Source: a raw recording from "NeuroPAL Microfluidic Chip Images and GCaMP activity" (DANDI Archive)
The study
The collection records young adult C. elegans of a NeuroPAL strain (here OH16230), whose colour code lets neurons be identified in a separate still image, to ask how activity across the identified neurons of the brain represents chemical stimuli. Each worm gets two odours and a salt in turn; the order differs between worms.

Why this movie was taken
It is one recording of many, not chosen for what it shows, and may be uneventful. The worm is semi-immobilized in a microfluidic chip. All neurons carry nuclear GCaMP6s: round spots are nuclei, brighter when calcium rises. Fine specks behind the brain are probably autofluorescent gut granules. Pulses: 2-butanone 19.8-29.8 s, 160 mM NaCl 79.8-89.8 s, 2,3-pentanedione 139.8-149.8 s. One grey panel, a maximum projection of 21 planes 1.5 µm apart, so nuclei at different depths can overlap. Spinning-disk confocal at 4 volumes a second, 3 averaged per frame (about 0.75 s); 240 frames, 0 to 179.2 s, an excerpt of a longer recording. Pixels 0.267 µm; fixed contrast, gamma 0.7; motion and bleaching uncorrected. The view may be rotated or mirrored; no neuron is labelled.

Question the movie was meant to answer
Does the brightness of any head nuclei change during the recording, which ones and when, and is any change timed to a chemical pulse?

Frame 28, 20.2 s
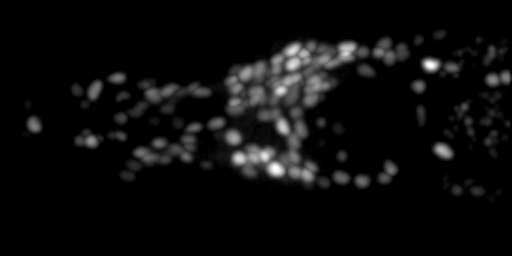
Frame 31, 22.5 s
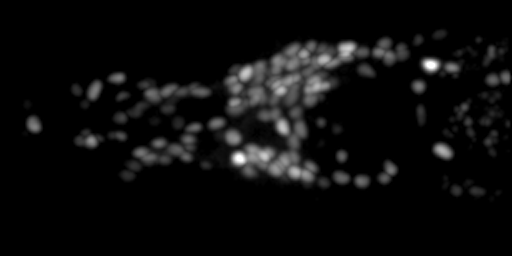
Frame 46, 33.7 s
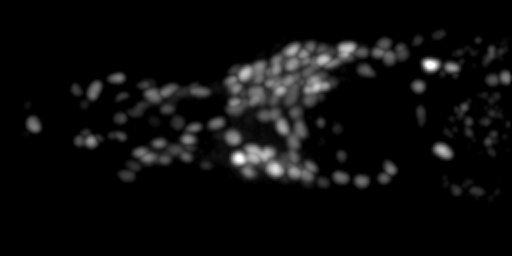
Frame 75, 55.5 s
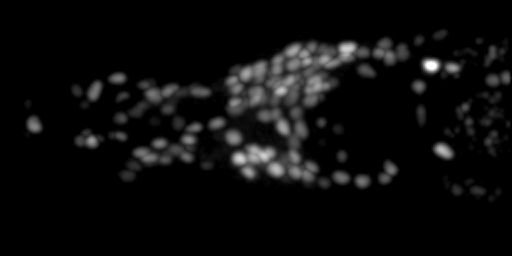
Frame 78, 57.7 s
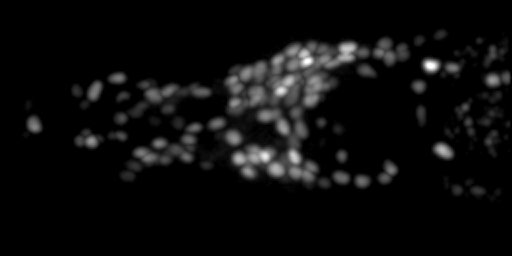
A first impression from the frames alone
Pulse onset may reset whichever network state is present. Seen: the coactive group drops within about 1.5 s of NaCl onset. Within about 2-4 s of pentanedione onset the opposing set (front smaller-ganglion cell, front larger-ganglion cell, isolated neuron behind the brain) drops instead. At butanone the coactive group was already falling. The coactive group then comes on 4-5 s into NaCl and into pentanedione. Inference: a pulse may end the current state, whichever it is, and then favour coactive ignition if the network is not refractory. This joins two facts the notes explain separately.

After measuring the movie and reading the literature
Chemical pulses interrupt brain states, but not reliably
In one worm a salt pulse briefly interrupted one brain-wide activity state and the opposite state faded as an odour pulse arrived, but across six worms only 4 of 18 pulses were followed by a state ending that had not clearly begun beforehand, so a general 'reset' is not established.

What is missing comes first: there were no buffer-to-buffer switches and only six worms, and the strictest available test of 'a pulse ends the current state' is not significant at its default setting (2 of 6 stable-state pulses, 11% expected, p=0.06; p 0.006 to 0.18 across nine settings).

In 6 of 6 worms two antagonistic sets alternate: R (the coactive group, probably reversal-like) and F (the opposing set, probably forward-like). These identities are inferred; no neuron is labelled.

The reader's description of the main worm is right. At salt onset 8 of 9 R nuclei fall within 0.45-1.2 s, the group going from 0.82 to 0.29, then rebounding from 84 s. F stays low, so the state is interrupted rather than replaced. No other partial R dip of this kind occurs in six movies. At pentanedione F falls from 0.49 to 0.21 in about 4 s, and R rises from 144.75 s. But F was already drifting down, two of nine F nuclei never depart from trend, including the isolated posterior one, and the start is uncertain by about a second. R was falling before butanone.

The generalisation is weak. The active state dropped at 10 of 18 pulses, against four expected, yet five of those falls clearly began before the pulse and a sixth is marginal. Four remain: main salt, main pentanedione, other3 salt, other4 pentanedione. Three end F and one, partially, R. No clean R ending appears in the five other worms. Five pulses left a steady state untouched: other2 pentanedione, other4 salt and all three in other5. Fall starts are not in excess after onset (5 v 3.4, p=0.26). The long gap between F ending and R starting is not a signature either, since similar gaps occur away from pulse onsets in two other worms.

Projection can merge nuclei and averaging blurs 0.75 s, and the excerpt omits about 40 s at the start; this limits latencies but cannot easily make opposite changes in many separate nuclei with under 0.35 px of movement.

The likeliest account is stimulus- and state-dependent biasing, as in the nearest paper opened, PMC6158224: odour removal switches AVA Low to High but does nothing when High. Suppression of reversal neurons by odour is also known (PMC12637446). What is left as new is one salt-timed, rebounding dip in one worm; cause untested. Coincidence remains plausible. A valve cue does too: falls cluster before onset (6 v 1.9, p=0.014, window chosen afterwards), and buffer-switch responses are reported (PMC13661047). The source papers could not be read.

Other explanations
1. Coincidence with spontaneous cycling, about 28%. FOR: transitions are frequent; 6 falls began in the 3 s before pulses; start-time test p=0.26; strict test p=0.06; main F drifted down before pentanedione. AGAINST: the NaCl dip with rebound is 1 of 1 in six movies; less strict filters gave p<0.01, though these admit pulses already in transition.
2. Valve, flow or pressure cue, perhaps slightly before the logged onset, about 12%. FOR: falls cluster at -3 to -0.3 s (6 v 1.9, p=0.014, window chosen after looking); the drop rate is already raised at -3 to -1.5 s. AGAINST: sensory nuclei follow the logged onset; no pulse-locked movement in main. No buffer-switch control.
3. Universal reset of whichever state is present (the reader's idea), about 8%. FOR: both directions in one worm; raw 10/18, p=0.0003. AGAINST: only 4 of 18 not clearly begun before onset; one R ending, partial, in one worm; five pulses with a steady state unaffected.
4. Imaging or projection artefact, about 2%. Projection can merge nuclei and averaging blurs 0.75 s, but the changes occur in many separate nuclei of both ganglia, in opposite sets.

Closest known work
Nearest: PMC6158224 (Kaplan, Nichols, Zimmer 2018; opened). Immobilised worms, odour switches, trials split by AVA High or Low, buffer-switch controls. Odour removal drives AVA Low to High (80% v 40%) and does nothing when High. Same: state-split logic, stimulus-driven entry into reversal state. Differs: odour removal, one neuron; no ending of the High state. Left as new here: one partial, rebounding dip of an ongoing R state at NaCl onset, n=1.
PMC13661047 (2026; passages opened): NeuroPAL-GCaMP6s, bacteria/buffer pulses; anti-correlated AVA and RME clusters weakly correlated with stimulus onset, weaker but similar responses to buffer-buffer switches. No test, in the passages read, of ending whichever state is present.
PMC12637446 (passages opened): food odour lowers AVA/RIM activity, glycerol raises RIM. So stimulus-driven suppression of reversal neurons is known.
PMC10617738 (passages opened): touch responses depend on motor state; other modality.
PMC4821011 (Gordus 2015, cited by PMC6158224): not available, a lead only.

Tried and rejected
Raw drop test looked strong (10/18, p=0.0003) but 5-6 falls precede the pulse. Drift filters left 6, 8 or 10 pulses (3, 4, 6 ended; p=0.005, 0.006, <0.001) or 9 (5 ended, p=0.002), but they still admitted main butanone and/or other4 butanone, which start at or before onset. A strict filter left 6 pulses, 2 ended, p=0.006 to 0.18 over nine settings; it also drops main pentanedione and other3 NaCl. Stable R alone: 2 of 3 v 33%, p=0.15. Fall-start timing p=0.26. An earlier reading that the 5 s gap marks an evoked switch was dropped. The half-crossing values for NaCl in a check are meaningless. Falls after pulse end: 8 v 4.5, p=0.06, window chosen after looking. Early sensory latencies in a check include false hits.

